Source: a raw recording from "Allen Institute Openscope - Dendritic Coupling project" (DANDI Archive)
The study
Awake, head-fixed mice, free to run on a wheel, watch Gabor-patch sequences and natural movies whose learned patterns are violated in later sessions. The authors image apical dendrites and cell bodies of pyramidal neurons together to test predictive-coding ideas about their coupling.

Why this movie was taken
It is one of many recordings, with movies in their habitual forward direction; it was not chosen for what it shows. Male mouse 661749 (Cux2-CreERT2;Camk2a-tTA;Ai93, 85 days old), anteromedial visual area. GCaMP6f in layer 2/3 pyramidal neurons brightens when calcium rises. Two simultaneous two-photon planes: left, nominal 60 µm, aimed at apical dendrites (may include upper somata); right, nominal 175 µm, aimed at cell bodies. A bright cell can ghost at the same spot in the other panel (crosstalk). Contrast is fixed, but set separately per panel. Clip 0 to 50.12 s, 160 frames, about 0.31 s apart, each averaging 3 raw frames (9.5 Hz); motion-corrected and denoised, so brief events are blurred. Scale not recorded. Movies: 'worms' 0.7–9.8 s, 'Touch of Evil' 10.8–19.8 s, 'flower' 20.8–29.8 s, 'Touch of Evil' 30.8–39.8 s, 'flower' 40.8–49.8 s, with 1 s blanks between. Running: near 0 until 37.5 s, about 24–28 cm/s from 37.5 to 45 s, then 0.

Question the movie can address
Does calcium signal in each plane change over the clip, where and when, and is any change related to the movies, the running or the other plane?

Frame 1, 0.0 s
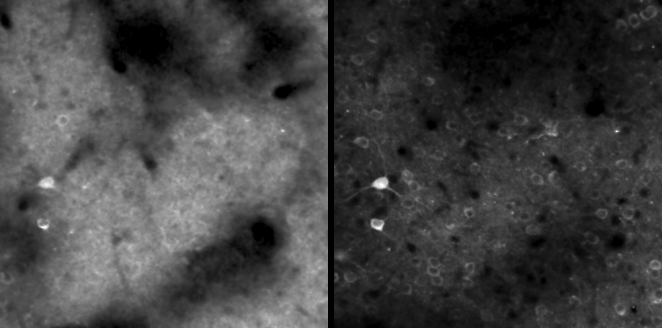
The system is a patch of higher visual cortex whose layer 2/3 pyramidal neurons receive feedforward input mainly on basal and proximal dendrites and much feedback input on apical tufts near the surface. Spikes and dendritic events admit calcium, which GCaMP6f reports with a decay of hundreds of milliseconds. Predictive-coding ideas propose that tufts carry expectations that somata compare with incoming input. Here the movies run in their learned direction, so the clip samples expected input, with a late running bout.

In the shallow plane, interwoven fine processes, probably mostly apical dendrites, merge into a diffuse glow, interrupted by unlabelled vessels and their shadows. In the deeper plane, many somata appear as thin rings because GCaMP6f is largely excluded from the nucleus; most are dim, consistent with low calcium just before the first movie, with the mouse still. Two neurons stand out, one filled across its nucleus and extending dendrites. They may be active, but strong expression or poor health could also explain this, and one frame cannot decide. Both recur at matching spots in the shallow plane, so those copies are probably crosstalk. A separate shallow ring without an obvious deep partner is probably a genuine upper soma.

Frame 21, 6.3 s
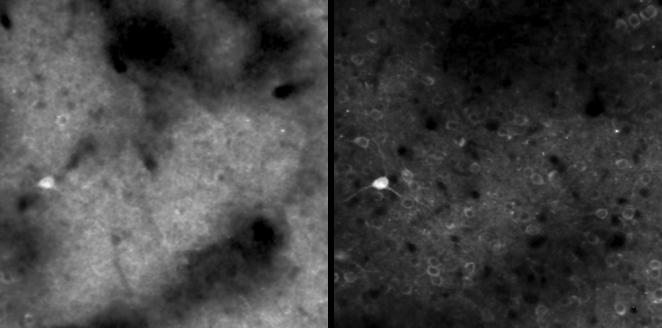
One deep-plane pyramidal neuron was probably coming off a burst of spiking as the clip opened. The lower of the two bright somata falls steeply by 0.9 s and is a faint ring by about 2–3 s, while its upper neighbour stays bright. A branched structure further across the deep plane also dims by 0.9 s. This pace fits calcium clearance plus GCaMP6f decay after firing stops. Both were already bright before "worms" began at 0.7 s, so the movie did not trigger that activity.

The lower cell was therefore active, whereas the upper neuron's steady, nucleus-filled signal now favours strong expression or poor health over a brief transient. The lower cell's shallow copy vanishes with it, supporting crosstalk.

As "worms" starts, two separate shallow puncta and one deep punctum brighten together, peaking at 0.9–1.3 s and fading by about 2.5 s. The shallow pair has no deep match, so crosstalk does not explain it; branches of one cell, or cells sharing input, might.

Otherwise activity looks sparse: a shallow punctum brightens around 4.1 s and soon fades, and a small deep soma peaks near 6.0 s, but neither plane shows a broad rise. The mouse is still, so running explains none of this.

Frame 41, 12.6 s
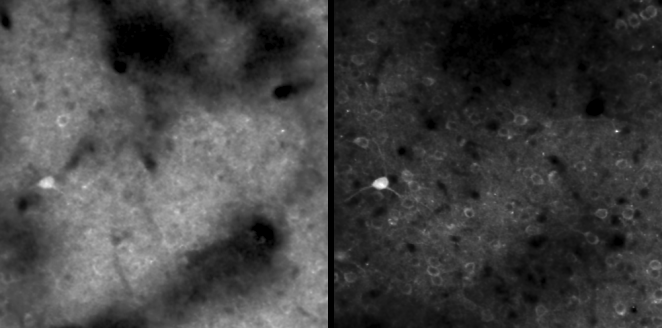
Late in "worms", four deep pyramidal neurons along the far side fire almost together, just after an upper layer 2/3 neuron bursts by itself. The shallow lower-edge soma jumps at 8.2 s, peaks at 8.5 s and is dim by 9.5 s, as expected if calcium enters during a few spikes and then clears. It has no deep counterpart, so it is a genuine upper soma and its signal should not be read as dendritic. At 8.8 s the far-side neurons brighten: one at the upper corner, two near midfield and one near the lower edge. They are nearly back to rings by 9.5 s. Their shared onset suggests common input, though a single event cannot show that.

A deep soma with a visible dendrite above the persistently bright neuron follows at 9.1–9.5 s and fades by 10.1 s. During the blank one far-side soma flickers near 10.7 s, and by 12.6 s another deep soma, below the persistently bright neuron, is clearly rising.

The diffuse glow of both planes swells by a little over 1% of the raw signal between about 5.5 and 9 s, then subsides through the blank and into "Touch of Evil". With the mouse still, this slow shared drift shows how much the neuropil signal wanders without running. A single presentation cannot show whether any cell prefers a scene.

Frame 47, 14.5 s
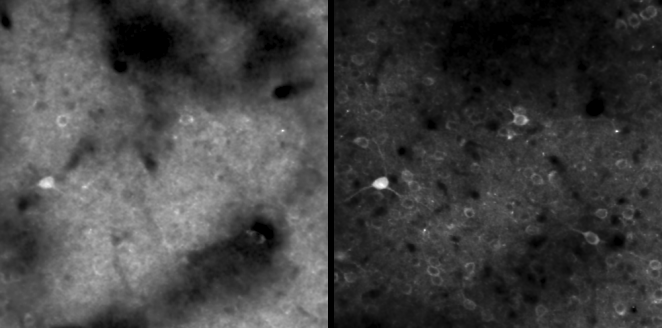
Several deep layer 2/3 pyramidal neurons probably fire almost together, about 3.7 s into "Touch of Evil". A deep soma below the persistently bright neuron has just peaked by itself at about 12.9–13.2 s and faded. Then a soma near the large dark vessel brightens sharply between 14.2 and 14.5 s, along with its short process. A soma touching it above becomes visible, and a cell just below also brightens. A more distant neuron with a long dendrite, perhaps already rising at 14.2 s, joins them. The abrupt onset fits calcium entering during spikes; the touching cells could share input, though spillover from the brightest may inflate its neighbours.

Shallow copies at the spots matching the main cluster and the distant neuron are probably crosstalk, the latter inside a vessel shadow, so they are not evidence of dendritic coupling. The remaining shallow processes show no broad rise.

The mouse is still, so running cannot explain this. A scene-driven response is plausible but so is spontaneous co-firing; the repeat near 34.5 s offers a test.

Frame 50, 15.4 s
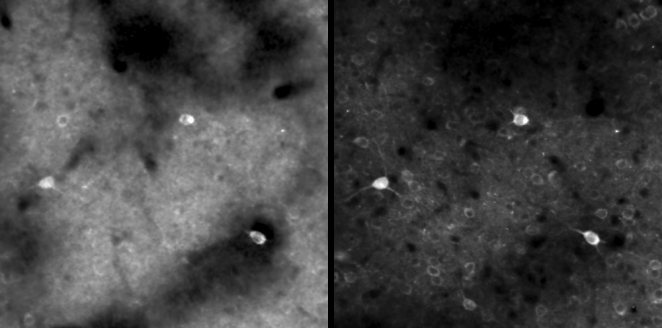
The co-firing seen at 14.5 s grows into a brief burst shared by a small group of deep pyramidal neurons, then begins to wane. Both touching somata and the distant neuron jump by 14.8 s, and the distant cell's dendrites light up with its soma, as expected if backpropagating spikes admit calcium there. One of those dendrites crosses a dark vessel and emerges beyond it as an oblique process running toward a soma at the far side. It brightens with the distant neuron, so it is most likely that neuron's own branch rather than input to the far-side cell. A soma near the lower edge joins at 14.8 s and is fading by 15.4 s.

The upper touching soma drops by 15.1 s while its partner stays bright, making spillover alone less likely. The partner and distant neuron dim by 15.4 s, probably as spiking ebbs and calcium clears.

Shallow copies rise and fall with these somata at matching spots, supporting crosstalk; the surrounding shallow processes show no broad rise. The mouse remains still, and scene-driven or spontaneous firing remains unresolved.

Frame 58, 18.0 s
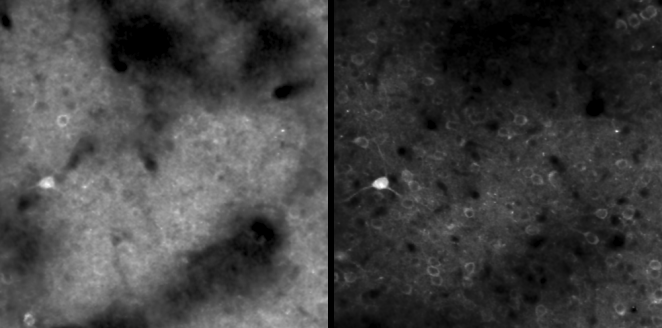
The small group that fired together has stopped spiking, and its neurons are clearing calcium. The partner near the large vessel and the distant neuron dim markedly by 15.8 and 16.4 s, then more slowly, and are back to faint rings by about 17–18 s. The distant cell's dendrites fade with its soma. This pace fits calcium removal plus GCaMP6f decay, with little or no further firing. The persistently bright neuron never dims, which further favours strong expression or poor health. The shallow copies vanish alongside their deep somata, again supporting crosstalk.

Firing ends while "Touch of Evil" continues, so these cells were not responding to the movie as a whole; a particular scene or spontaneous activity remains possible.

Other cells act briefly and separately. A deep soma in the dim vascular region brightens at 16.4–16.7 s and is gone by 17.0 s. At 18.0 s the shallow lower-edge soma, probably the one active at 8.5 s, brightens without an obvious deep counterpart. The mouse is still.

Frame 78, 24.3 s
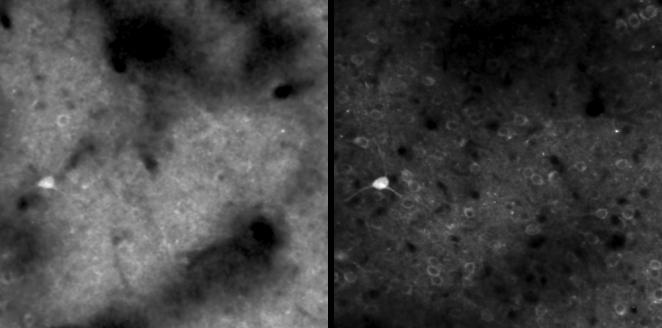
Sparse, cell-by-cell firing continues as the screen passes from "Touch of Evil" through the blank into "flower". The shallow lower-edge soma stays bright at 18.9 s and is faint by 20.2 s, and the far-side lower-edge deep soma fires alone at 18.6 s. The deep soma below the persistently bright neuron, the one that faded at the start, climbs slowly from 19.2 s and peaks at 20.2 s, so movie offset at 19.8 s did not start it. Its shallow crescent sits at the matching spot and is probably crosstalk. The isolated shallow ring instead jumps within the blank, at 20.2 s, with no deep partner, supporting a genuine upper soma; offset or chance could explain it.

As "flower" begins, the same two shallow puncta and deep punctum that flashed together at the start of "worms" do so again, at 21.4–22.1 s. This repeat makes one cell's branches, or shared input, likelier than chance.

About 1.3 s into "flower", several scattered deep somata brighten modestly at 22.1 s and fade by 23.3 s. Two are members of the group that burst in "Touch of Evil": the lower touching soma and the lower-edge soma, with the distant neuron barely rising. So this group can co-fire, more weakly, outside that scene. The mouse is still, and neither plane shows a broad rise.

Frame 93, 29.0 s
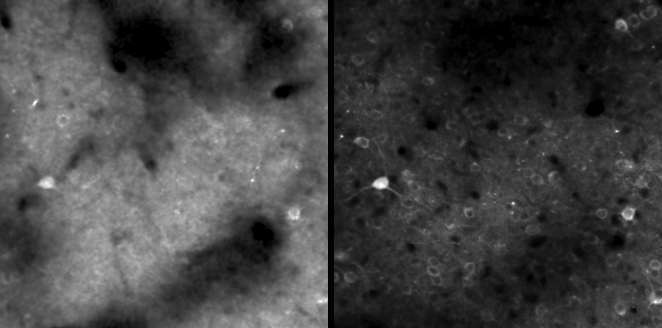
After about four nearly quiet seconds, the far-side deep pyramidal neurons fire together again, about 8.2 s into "flower". From 28.7 to 29.0 s, four separated somata brighten: one at the upper corner, one below midfield, one near the lower edge with its process, and, more weakly, one just above the midfield cell. The same four flashed together at 8.8 s, during "worms". Their renewed synchrony suggests shared input rather than chance, and the change of movie argues against one preferred picture, although both events fall about 8 s after movie onset. The abrupt rise fits calcium entering during spikes. Each brighter soma has a shallow copy at the matching spot, so those are probably crosstalk. Before this, only a small deep soma brightens clearly, at 25.8 s, and it is gone by 26.5 s.

One shallow signal looks genuine. Puncta along a thin process appear by 27.4 s and the process is clearer at 29.0 s, with no obvious deep match. It starts before the deep somata, so they probably did not drive it; a dendrite or axon of an unseen cell is possible. Another short shallow process flashes at 28.7–29.0 s, also unmatched.

The mouse is still, and the surrounding shallow glow rises by less than 1%, within its earlier drift. The repeat near 49.0 s tests a scene response.

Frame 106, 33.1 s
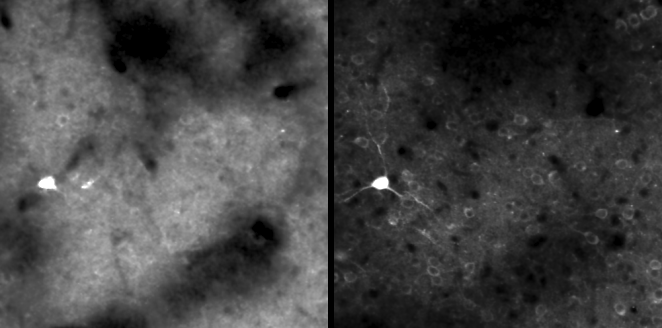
The persistently bright deep pyramidal neuron probably fires a strong burst about 2 s into the second "Touch of Evil". Between 32.5 and 33.1 s its soma surges and its processes light up far from the cell body, as expected if backpropagating spikes open dendritic calcium channels. Its responsiveness corrects the emphasis on poor health: high expression or resting calcium better explains its steady glow.

The shallow copy of this soma is probably crosstalk. A cluster of short shallow processes beside it, faintly visible earlier, brightens too without an obvious deep match. These may be its apical branches, a first candidate for genuine soma-dendrite co-activation, though another cell's dendrite is possible.

The deep neurons active at 29.0 s are dim by 29.6 s, before "flower" ends. The shallow beaded process outlasts them, fading over about 2 s, supporting a separate source. As "Touch of Evil" starts, another shallow process beside the lower vessel flares at 31.2–31.8 s and fades, again without an obvious deep match. The same spot glowed more weakly just after the first showing began, so a dendrite or axon responding to movie onset is possible.

The mouse is still, and the persistent neuron did not flare near 13.1 s, so a reliable scene response from it is unsupported.

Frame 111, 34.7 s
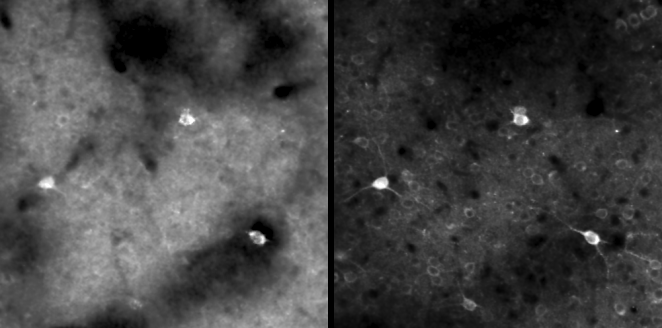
The same small group of deep pyramidal neurons fires again at nearly the same point in "Touch of Evil", so a scene-driven response becomes more plausible. It is not proved: two presentations cannot measure reliability, and two of these cells also co-fired weakly in "flower" at 22.1 s, so the group can be recruited by other means. The lower touching soma rises modestly at 33.7 s and strongly by 34.4 s, with its upper partner weaker. The distant neuron climbs from about 34.0 s, and its dendrites fill at 34.7 s, 3.9 s into the movie, as expected from backpropagating spikes. The lower-edge soma also joins, as it did about 4 s into the first showing. The oblique process toward the far-side soma fills with the distant neuron's other dendrites, as expected if it is that cell's branch emerging from behind the vessel.

Shallow copies at matching spots again suggest crosstalk, and the surrounding shallow processes stay level. The mouse is barely moving at most.

The persistently bright neuron's burst ebbs, its dendrites dimming from 33.4 s. The neighbouring shallow processes fade in parallel, fitting its apical branches without proving the link.

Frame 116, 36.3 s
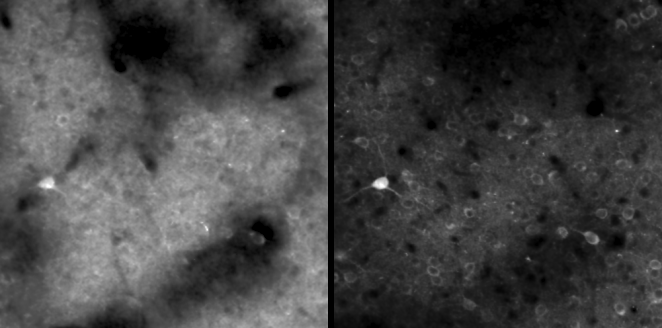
The "Touch of Evil" group finishes its second burst, with its neurons peaking about 3.9–4.2 s into the movie, close to the 4.0–4.3 s of the first showing. The distant neuron, its dendrites and the lower-edge soma are brightest near 35.0 s. The dendrites, including the oblique branch, fade first, by 35.3–35.6 s, as expected if calcium clears faster from thin branches with high surface-to-volume ratio. The touching somata and lower-edge soma near faint rings by 35.9–36.3 s, while the distant neuron still keeps about a fifth of its peak signal. Their shallow copies fade with them. The decline runs at about the same pace as after the first showing, so calcium handling looks unchanged.

Other cells then fire briefly. Two neighbouring deep somata brighten at 35.3 s and fade by 35.9 s, the far-side neurons flicker weakly at 35.3 s, and a soma beside the distant neuron rises at 36.3 s. That soma was silent at 16.4–16.7 s, so it does not repeat an event from the first showing.

A short shallow process brightens from 35.9 s without an obvious deep match, at the spot that flashed near 4.1 s, probably a local dendritic or axonal event. The mouse is nearly still, and the broader shallow glow changes by less than 1%.

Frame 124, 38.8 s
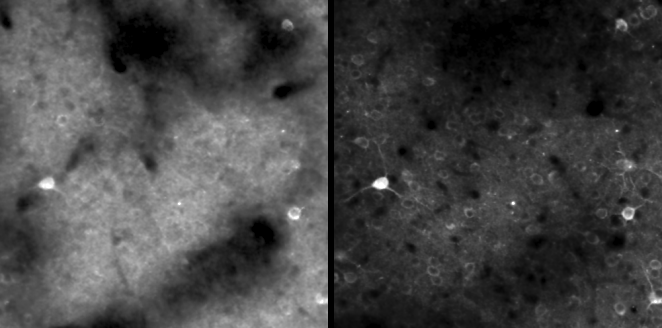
The start of running brings no immediate population response, although its onset is known only to within a 2.5 s average. Few cells fire from 37.5 to 38.5 s, and the soma beside the distant neuron and an isolated soma in the upper dim vascular region, both already bright by 37.2 s, fade as their calcium clears.

Then, by 38.8 s, the far-side deep pyramidal neurons fire together within about a third of a second. The upper-corner, below-midfield and lower-edge somata brighten, and a spray of fine dendrites lights up around the soma above the middle one, fitting backpropagating spikes or dendritic calcium events. These are the same four cells that fired together at 8.8 and 29.0 s. Shallow copies at matching spots are probably crosstalk, as is a paired punctum that is stronger in the deep plane.

The earlier events came with the mouse still and during other movies, and at this point of the first "Touch of Evil" only the lower-edge cell fired, at 18.6 s. A recurring ensemble with shared input therefore seems likelier than tuning to one scene or a locomotion response, though running may strengthen it. The fine texture of both planes has begun to change, as expected from a small depth shift when the mouse moves, so faint new structures need caution.

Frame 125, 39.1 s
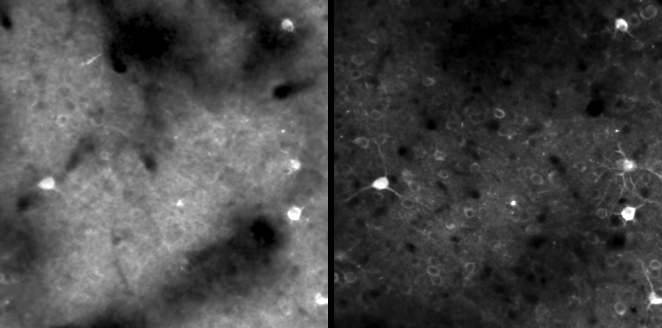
The far-side deep pyramidal neurons are still building their shared burst early in the running bout, rather than giving a single brief spike volley. From 38.8 to 39.1 s, the upper-corner, below-midfield and lower-edge somata all brighten further, as expected if spiking continues and calcium enters faster than it is cleared. This is their strongest event so far, with signals more than twice those at 29.0 s. The below-midfield soma turns from a ring to nearly filled, probably because out-of-focus cytoplasm and display saturation mask its nucleus. The soma above it now clearly brightens with its dendrites, and more distant fine branches emerge. Its dendrites were already visible when its soma was only modestly bright, but this frame rate cannot separate dendritic initiation from backpropagation.

The shallow copies brighten in step, again suggesting crosstalk. One short shallow process near the upper vessel lights up without an obvious deep match, so it is probably a genuine local dendritic or axonal event. One separate deep soma also brightens, but most remain dim. The diffuse glow of both planes nevertheless rises by about 1% as the group fires. That could be neuropil recruited with it, but scattered light from the bright cells or a depth shift could contribute.

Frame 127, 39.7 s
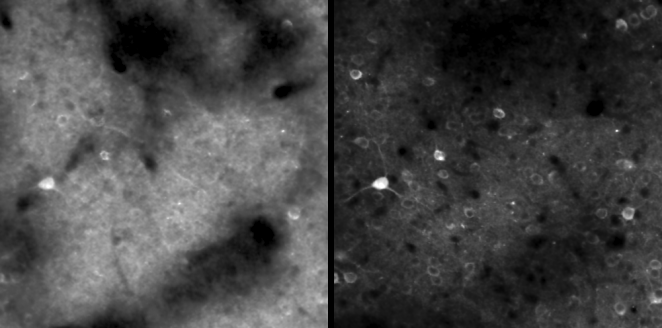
The far-side deep pyramidal neurons stop or sharply reduce spiking and clear calcium, while other deep cells take over. Their dendrites dim by 39.4 s and are almost gone by 39.7 s, ahead of the somata, again as expected from faster clearance in thin branches. The below-midfield neuron stays brightest but regains its ring as cytoplasmic signal falls; the others are much dimmer. Their shallow copies and the paired punctum fade in parallel, supporting crosstalk. Because running and "Touch of Evil" both continue, neither sustains this group's firing.

A central deep soma brightens sharply by 39.4 s and another, toward the opposite upper side, by 39.7 s, while the one already rising at 39.1 s also stays bright. Matching shallow signals are probably crosstalk. The short shallow process near the upper vessel fades, but a longer thin one and a faint ring beside it become clearer without a deep match. They have emerged gradually since 38.5 s, as the tissue texture changed, so a depth shift during running may have brought this upper neuron and its process into focus without any firing.

Activity shifts between sparse cells during running, and the diffuse glow falls back about halfway with the far-side group, so no sustained broad rise follows.

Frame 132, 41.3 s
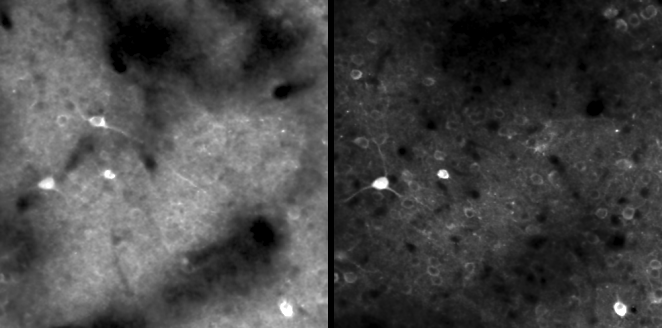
An upper layer 2/3 neuron fires a brief burst during the blank, and its dendrites carry the calcium rise too. This shallow soma, a faint ring at 40.0 s, brightens with its two processes at 40.3 s, peaks at 40.7 s and is already clearing by 41.3 s. No matching deep cell appears, so the signal is genuine and exceeds what a focus change alone would give. This clarifies the earlier note: the thin process beside it is probably its dendrite. A second thin segment beyond the vessel shadow rises and falls in step, so it may be a continuation. The neighbouring shallow ring stays level, so movie offset did not drive upper cells generally.

The deep cells active earlier fade, while the soma just below the central one climbs steadily. The far-side neurons flash together once more at 41.0 s, weakly, led by the soma above the middle one. A separate lower-edge deep soma rises at 41.0 s and surges by 41.3 s, just after "flower" begins, when fine deep branches also appear. Matching shallow somata are probably crosstalk. Running continues, so it, scene onset and spontaneous firing remain confounded. More cells take turns firing than during the still period, and the diffuse glow climbs by about 1% again, although most cells stay dim.

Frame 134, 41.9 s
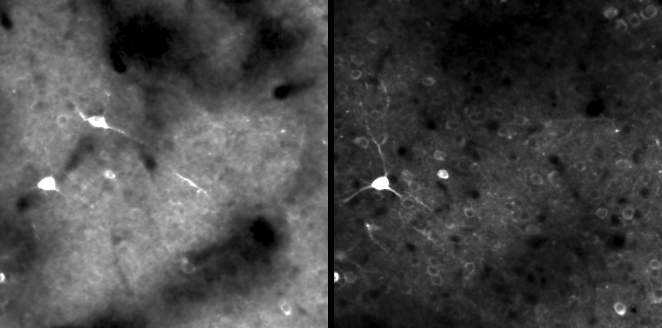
The shallow upper layer 2/3 neuron fires a second burst before its calcium has fully cleared. Its soma, fading at 41.3 s, is brighter again by 41.9 s, along with both dendrites. The thin segment beyond the vessel shadow flares in the same frame, again without an obvious deep match. This second joint rise strengthens the case that it is the same cell's dendrite, though hidden continuity or shared input cannot be settled here.

The persistently bright deep neuron also bursts: its soma and branching dendrites intensify at 41.6 s and stay bright, fitting backpropagating spikes. Its shallow soma brightens in step, probably crosstalk. The short shallow processes beside it, which flared at 33.1 s, do not change at all, so their identification as its apical branches weakens.

The lower-edge and central deep somata clear calcium, while an edge soma and a separate deep process brighten by 41.9 s. Running and early "flower" remain confounded. The diffuse glow of both planes holds about 1% above its level before running, a shift no larger than the drift seen late in "worms" with the mouse still.

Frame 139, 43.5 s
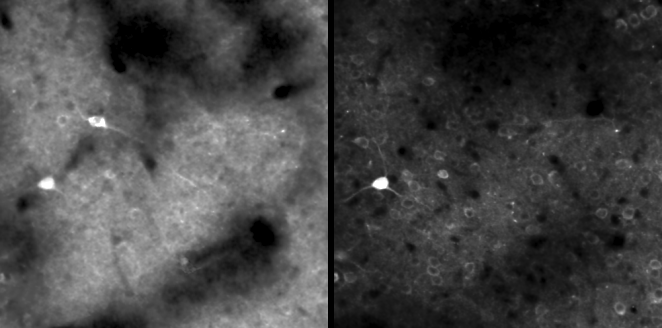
The shallow upper neuron ends its second burst and clears calcium while running and "flower" continue. Its soma stays bright through about 42.9 s and regains a ring with a dark nucleus by 43.5 s, as its two dendrites dim. The segment beyond the vessel shadow peaks near 42.2 s and is faint by 43.2 s. Its earlier decline fits faster clearance in a thin branch of this cell, but a separate dendrite with shared input remains possible.

The persistently bright deep neuron's strong burst ends, as its dendrites lose signal from 42.2 s. Its soma stays near the display ceiling, and its edges remain brighter than before the burst instead of settling within about 2 s as they did after 33 s, so weaker firing or raised calcium probably continues. The central, edge and lower-edge deep somata fade.

At 42.6 s, paired puncta appear at matching spots in both planes. The deep ones remain clearer at 43.5 s, so a deep dendrite or axon is probably the source, with shallow crosstalk. The scattered somata seen 1.3 s into the first "flower" show no clear repeat, weakening a reliable scene response, though running now differs. The diffuse glow keeps its small elevation and starts to ease.

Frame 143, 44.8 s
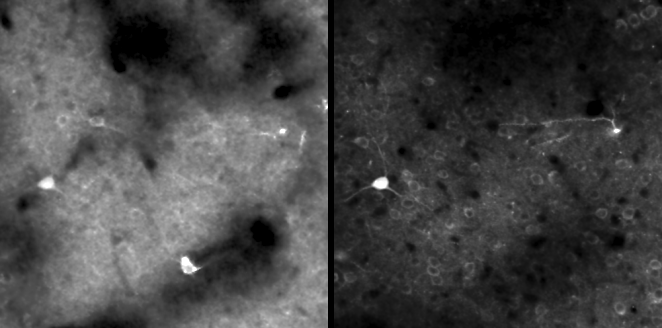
A deep dendritic arbor and a second upper neuron become active about 4 s into "flower", while the mouse is still running. The long, horizontal deep process beside the large vessel is faint until 44.1 s, brightens slightly at 44.4 s and lights up along its length by 44.8 s, together with a compact spot at its end and finer branches. This fits spikes invading the dendrites or a dendritic calcium event; no full soma is visible to tell which.

The spot has a shallow copy, so crosstalk is possible. However, one short shallow process beside it flares in the same frame without an obvious deep match, so a trunk crossing both planes is another explanation and a candidate for true cross-plane coupling. A second shallow process nearby had already been climbing since about 43.5 s, so it is a poorer match.

Separately, a shallow soma beside the lower vessel shadow climbs steadily from 43.8 s, with its process and no deep match, suggesting repeated spiking. The earlier upper neuron clears to a faint ring. No comparable events were noted at this point of the first "flower", and the diffuse glow of both planes stays level.

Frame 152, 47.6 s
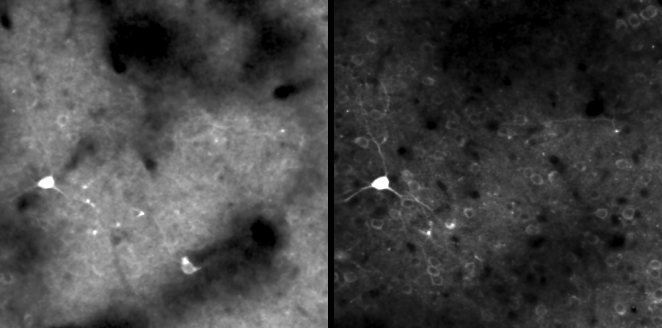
The persistently bright deep neuron begins another burst at 47.6 s, about 6.8 s into "flower". Its soma and dendrites intensify together, fitting backpropagating spikes, after staying steady from 46 to 47.3 s. Shallow puncta near it are already clear at 47.3 s. Some have no obvious deep match, renewing the case for apical branches, but their earlier rise leaves another cell's dendrites possible. Two others match a deep spot that appears at 46.7 s and a deep soma bright at 47.6 s, so those are probably crosstalk.

The horizontal deep arbor loses most of its calcium signal by 45.4–45.7 s. One short shallow process fades with it, keeping that one as a candidate for a shared trunk, but another stays bright until about 46.0 s and so probably has its own source.

Below the persistent neuron, a deep soma peaks near 45.7 s and clears by 46.7 s; its shallow copy follows. The shallow soma by the vessel shadow regains a dark nucleus by 47.6 s.

Running stops at about 45.0 s. The diffuse glow of both planes peaks near 45.7 s and then sinks by about 1%, so a small running-related component is possible, although individual cells keep firing. Depth shift or slow drift could produce the same fall.

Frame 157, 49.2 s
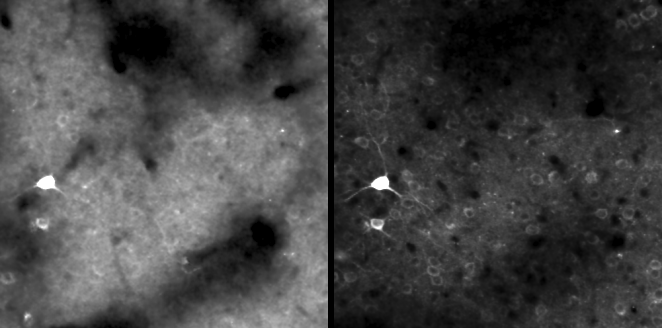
The persistently bright deep neuron ends its burst and clears calcium, while a neighbour begins firing. The bright neuron's dendrites light up far from the soma at 47.9 s and then fade, again fitting backpropagating spikes. Most nearby shallow puncta gain nothing at that peak and are nearly gone by 48.5 s, which argues against their being its apical branches. Only the nearest short process rises with the burst, from 47.9 s, and stays bright until about 48.5 s, so it remains a weak candidate for coupling.

The shallow lower-edge soma fires a third separate burst, rising from 48.2 s, peaking at 48.5–48.9 s and already fading by 49.2 s. It has no deep match, so it is genuine upper-neuron activity, and its timing within each movie differs from the earlier bursts.

Below the bright neuron, the same soma that faded at the clip's start rises faintly by 48.9 s and sharply by 49.2 s, suggesting new spikes. Its shallow copy follows, probably as crosstalk. The shallow soma by the vessel shadow clears to a faint ring.

The far-side group active 8.2 s into the first "flower" shows no clear repeat by 49.2 s, 8.4 s into this one. With the mouse still both times, this weakens a reliable scene response. Neither plane rises broadly.

